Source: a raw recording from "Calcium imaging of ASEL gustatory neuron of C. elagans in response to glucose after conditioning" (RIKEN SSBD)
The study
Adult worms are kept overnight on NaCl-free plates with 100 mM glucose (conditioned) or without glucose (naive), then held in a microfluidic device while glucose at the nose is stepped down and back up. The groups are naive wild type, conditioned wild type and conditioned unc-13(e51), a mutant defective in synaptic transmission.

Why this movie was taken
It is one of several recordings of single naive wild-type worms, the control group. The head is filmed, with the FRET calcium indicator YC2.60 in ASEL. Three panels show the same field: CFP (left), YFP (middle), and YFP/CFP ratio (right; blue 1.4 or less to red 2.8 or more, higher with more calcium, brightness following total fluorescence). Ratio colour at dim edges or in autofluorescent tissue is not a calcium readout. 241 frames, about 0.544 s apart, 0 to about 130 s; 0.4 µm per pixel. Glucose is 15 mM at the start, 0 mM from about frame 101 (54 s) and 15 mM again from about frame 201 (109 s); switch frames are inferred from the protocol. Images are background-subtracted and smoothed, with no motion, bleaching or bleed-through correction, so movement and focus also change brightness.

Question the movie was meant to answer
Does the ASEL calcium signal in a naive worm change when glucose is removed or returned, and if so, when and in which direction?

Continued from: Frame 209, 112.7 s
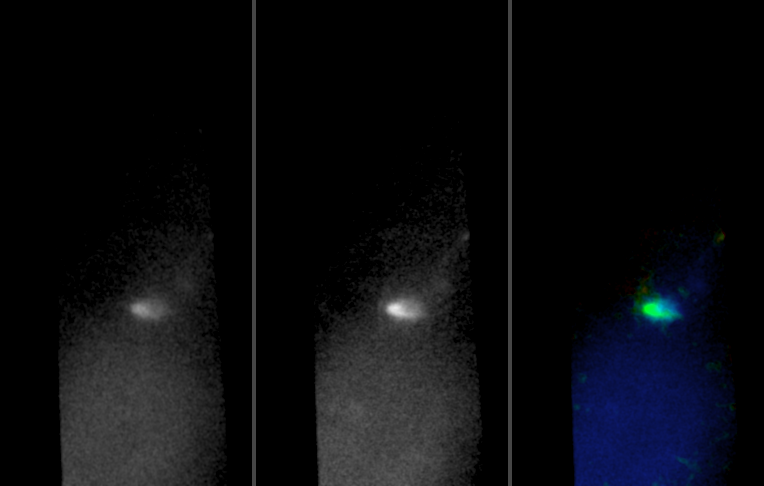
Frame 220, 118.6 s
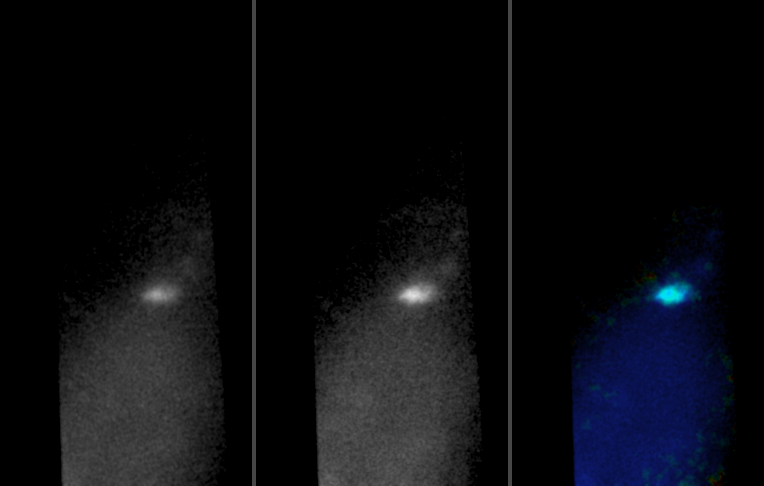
ASEL's calcium falls back almost to its pre-removal level within about 10 s of the inferred glucose return, meeting the test set in the last note for a clear off-response. The cell-body ratio goes from about 2.0 at 112.7 s to roughly 1.8 by 114.8 s and 1.75 by 116.5 s. It then wavers slightly and ends near 1.75. The ratio is low both when the head is drawn back at 116.5 s and after it moves toward the nose by 118.6 s, so position does not set it, although both channels are dimmer at the end, probably from focus.

Glucose has probably removed the drive that kept calcium entering, letting pumps and exchangers restore near-resting calcium. The reversal also argues that the long plateau was not irreversible drift. The decay is about as fast as that of the spontaneous transient near 44 s, so its timing, ending an elevation of nearly a minute, is the stronger evidence. It cannot show whether ASEL senses glucose itself or is driven by other neurons.

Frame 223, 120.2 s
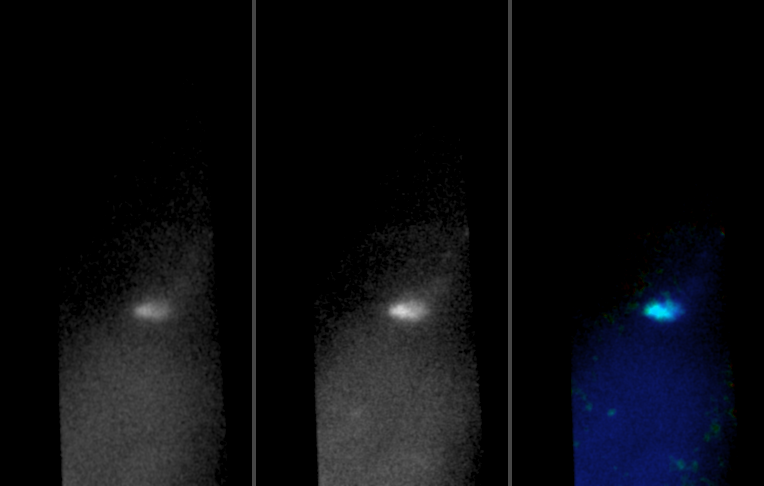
ASEL's calcium stays near its pre-removal level about 11 s after the inferred glucose return, so the fall has levelled off without a clear undershoot. The brightest part of the soma reads about 1.75 to 1.8 at the start and roughly 1.75 at the end; a slight rise to about 1.85 at 119.2 s lasts a single frame and is not evidence of renewed calcium entry. Clearance and the small resting entry are probably back in balance.

The head draws back by less than half a soma length, mostly in the last half second, while the ratio barely changes, which supports the earlier conclusion that position does not set the low reading. The dimmer front of the soma now reads lower than the rear, but dilution by tissue light could explain that without a calcium gradient. A spontaneous rise like those before the switch could still follow, so only a longer low period would strengthen the off-response.

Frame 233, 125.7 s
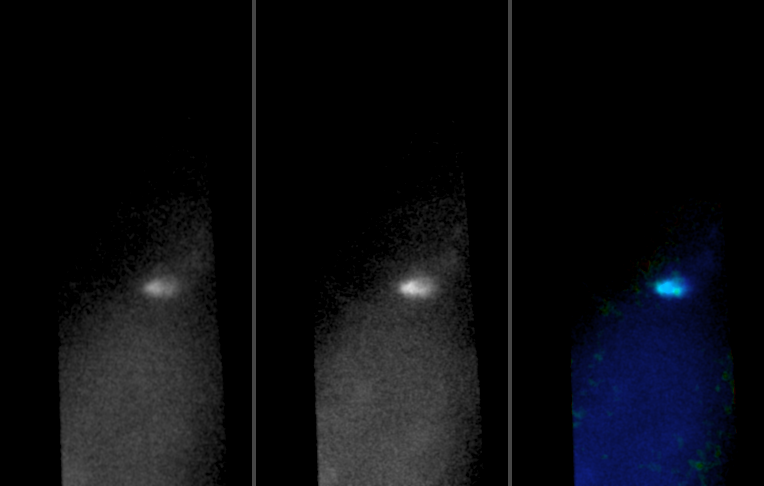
ASEL's calcium stays low about 16 to 17 s after the inferred glucose return, with neither a rebound nor a clear undershoot. The brightest part of the soma holds a ratio near 1.75 to 1.8 and ends at roughly 1.7, the level seen just before glucose removal. Weak resting entry and clearance are probably balanced again, with no strong drive on the cell.

The head draws back until 123.0 s, then moves toward the nose, yet the ratio hardly follows. The front of the soma reads lower at full retraction, probably because focus and tissue light changed. The process reappears around 121.3 to 123.0 s with a low ratio, unlike its high readings in the glucose-free period; this fits calcium falling there too, but it is still too dim to be firm evidence.

The low period since about 116.5 s strengthens the off-response, but is only about as long as the quiet stretch before the 41 s transient, so a spontaneous contribution remains possible.

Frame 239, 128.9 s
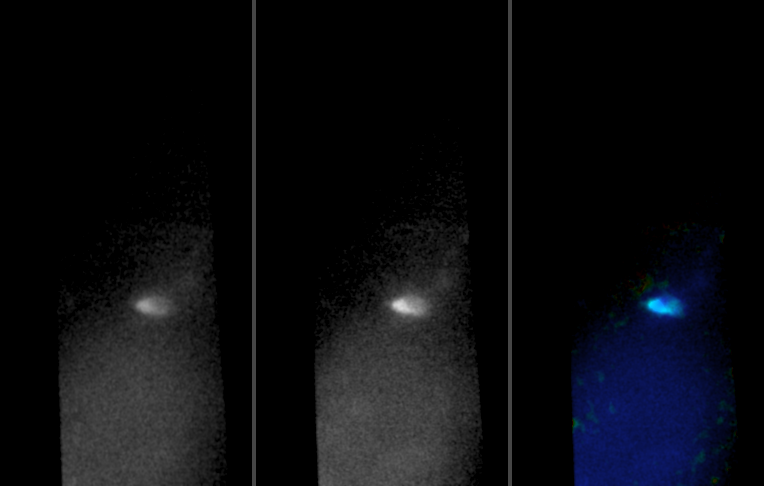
ASEL's calcium remains near its pre-removal level about 20 s after the inferred glucose return, with no sustained rebound. The cell-body ratio rises by only about 0.05, to roughly 1.7, between 126.2 and 127.3 s, then returns to about 1.65 by 127.8 to 128.9 s. This small bump comes with the head at or near its most forward position, before the head draws back by most of a soma length, so focus could explain it as easily as a brief calcium entry. Resting entry and clearance are probably still balanced.

The low period since 116.5 s now lasts about 12 s, slightly longer than the dip before the 41 s transient, which modestly strengthens the off-response. Over the whole recording, this naive worm's ASEL calcium rises within about a second of the inferred glucose removal, partly relaxes, and falls within seconds of its return. That pattern fits an off-excited response, but one trial on a fluctuating baseline cannot prove it, or tell whether ASEL senses glucose itself or receives input from other neurons.

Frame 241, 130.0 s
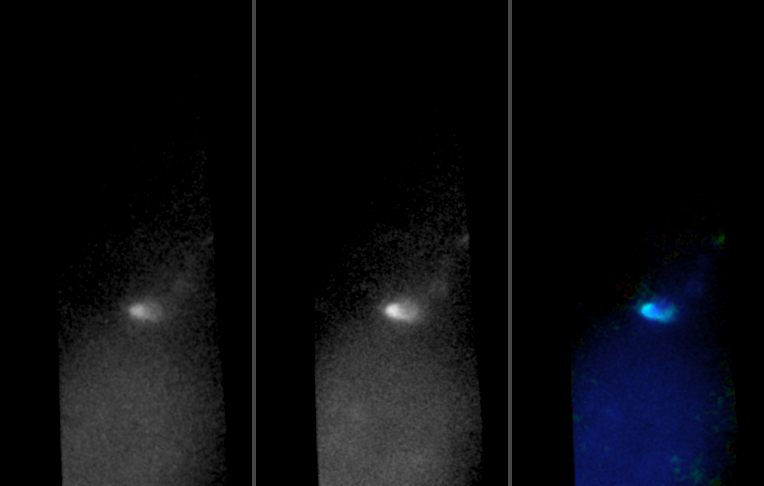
ASEL ends the recording with calcium still near its pre-removal level, about 21 s after the inferred glucose return. The cell-body ratio stays at about 1.65 while the head draws back by another quarter of a soma length or so, so resting calcium entry and clearance probably remain balanced. The lower-ratio patch toward the front of the soma shifts from frame to frame with this movement, which favours focus and tissue light over a calcium gradient.

As the head retracts, the spot on the process near the field edge reappears with a mid-range ratio of about 2, although the soma is low. That is below most of its readings in the glucose-free period, so it does not overturn the suggestion that calcium fell there too, but two faint frames at the field edge cannot confirm it.

The last second adds little to the off-response already described, and the film stops too soon to show whether spontaneous swings resume in restored glucose.

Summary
ASEL is a taste neuron best known from other work for being excited by salt increases, through cGMP-gated channels and then the L-type calcium channel EGL-19 (PMC6401061). Its calcium reflects entry against removal by pumps and exchangers; YC2.60 reports the balance as YFP/CFP ratio.

In 15 mM glucose, ASEL was not silent. The cell-body ratio wandered between about 1.65 and 2.1, including a transient that rose in 2.7 s to 41.2 s and decayed in about 5 s. At glucose removal (inferred at 54 s), it left a flat 1.65 between 54.2 and 54.7 s, reached 2.15 at 55.2 s and held 2.6 to 2.65 from 57.4 to 62.8 s. It then relaxed unevenly, with small secondary rises near 77, 85 and 93 s, to about 2.1 at 97 to 105 s and 2.0 at 107.3 s, suggesting weaker but continuing calcium entry.

After an uptick to 2.2 at 108.3 s, about when glucose was inferred to return, the ratio slid from 110.5 s, reached about 1.75 by 116.5 s and ended near 1.65, its level before removal. The head moved repeatedly, but its position did not set these main levels.

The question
Yes. ASEL calcium rises when glucose is removed and falls after it returns. The rise begins within about a second of the inferred switch and is about 1.0 ratio units, twice the largest spontaneous swing here (0.45). The raised state persists, reduced, at 78.5 and 107.3 s, and the fall runs from 110.5 through 112.7 to 116.5 s, with low calcium at 130.0 s. CFP and YFP change in opposite directions during the rise. The tissue's own YFP/CFP ratio drifts slowly upward through the film, with no step at removal and no fall at return, so a channel artefact is unlikely.

One trial cannot exclude coincidence, since spontaneous transients occur, but three other naive recordings in the dataset rise within about a second of the same frame and fall after glucose returns. In one of these the ratio was already climbing, the step was small, and most of the fall came before the return, so that worm is weaker evidence. In two of them a spontaneous transient before the switch approached or exceeded the response in size, so timing is better evidence than size. The switch times remain inferred. One naive worm cannot show an effect of conditioning. Nor does it show whether ASEL senses glucose itself; a conditioned *unc-13* worm responds in the same directions, which makes fast synaptic input an unlikely requirement.

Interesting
1. ASEL fluctuates in constant glucose, most clearly near 41 s. I am sure of that transient, less so of the smaller swings, where focus may contribute. The other naive worms I compared have transients too, and the conditioned *unc-13* worm also fluctuates, so synaptic input may not be needed. Long recordings without a switch, in naive wild-type and naive *unc-13* worms, would test synaptic input; dense-core vesicle mutants would test peptide input.

2. The raised state partly relaxes yet lasts nearly a minute, so ASEL might signal both the change and the continued absence of glucose. The persistence is sure. Adaptation is a guess, though the return to the same 1.65 baseline argues against bleaching as the cause of the sag. Longer and graded removals, with osmolarity-matched sorbitol controls, would help.

3. The head jumps toward the nose at 41.7 s, just after a calcium rise, and again near 110 s after the uptick. ASEL activity might bias movement, or a shared network state might drive both. Confidence is low, because many moves lack a calcium change. Cross-correlating motion and calcium across worms, then stimulating ASEL optogenetically, would test this.

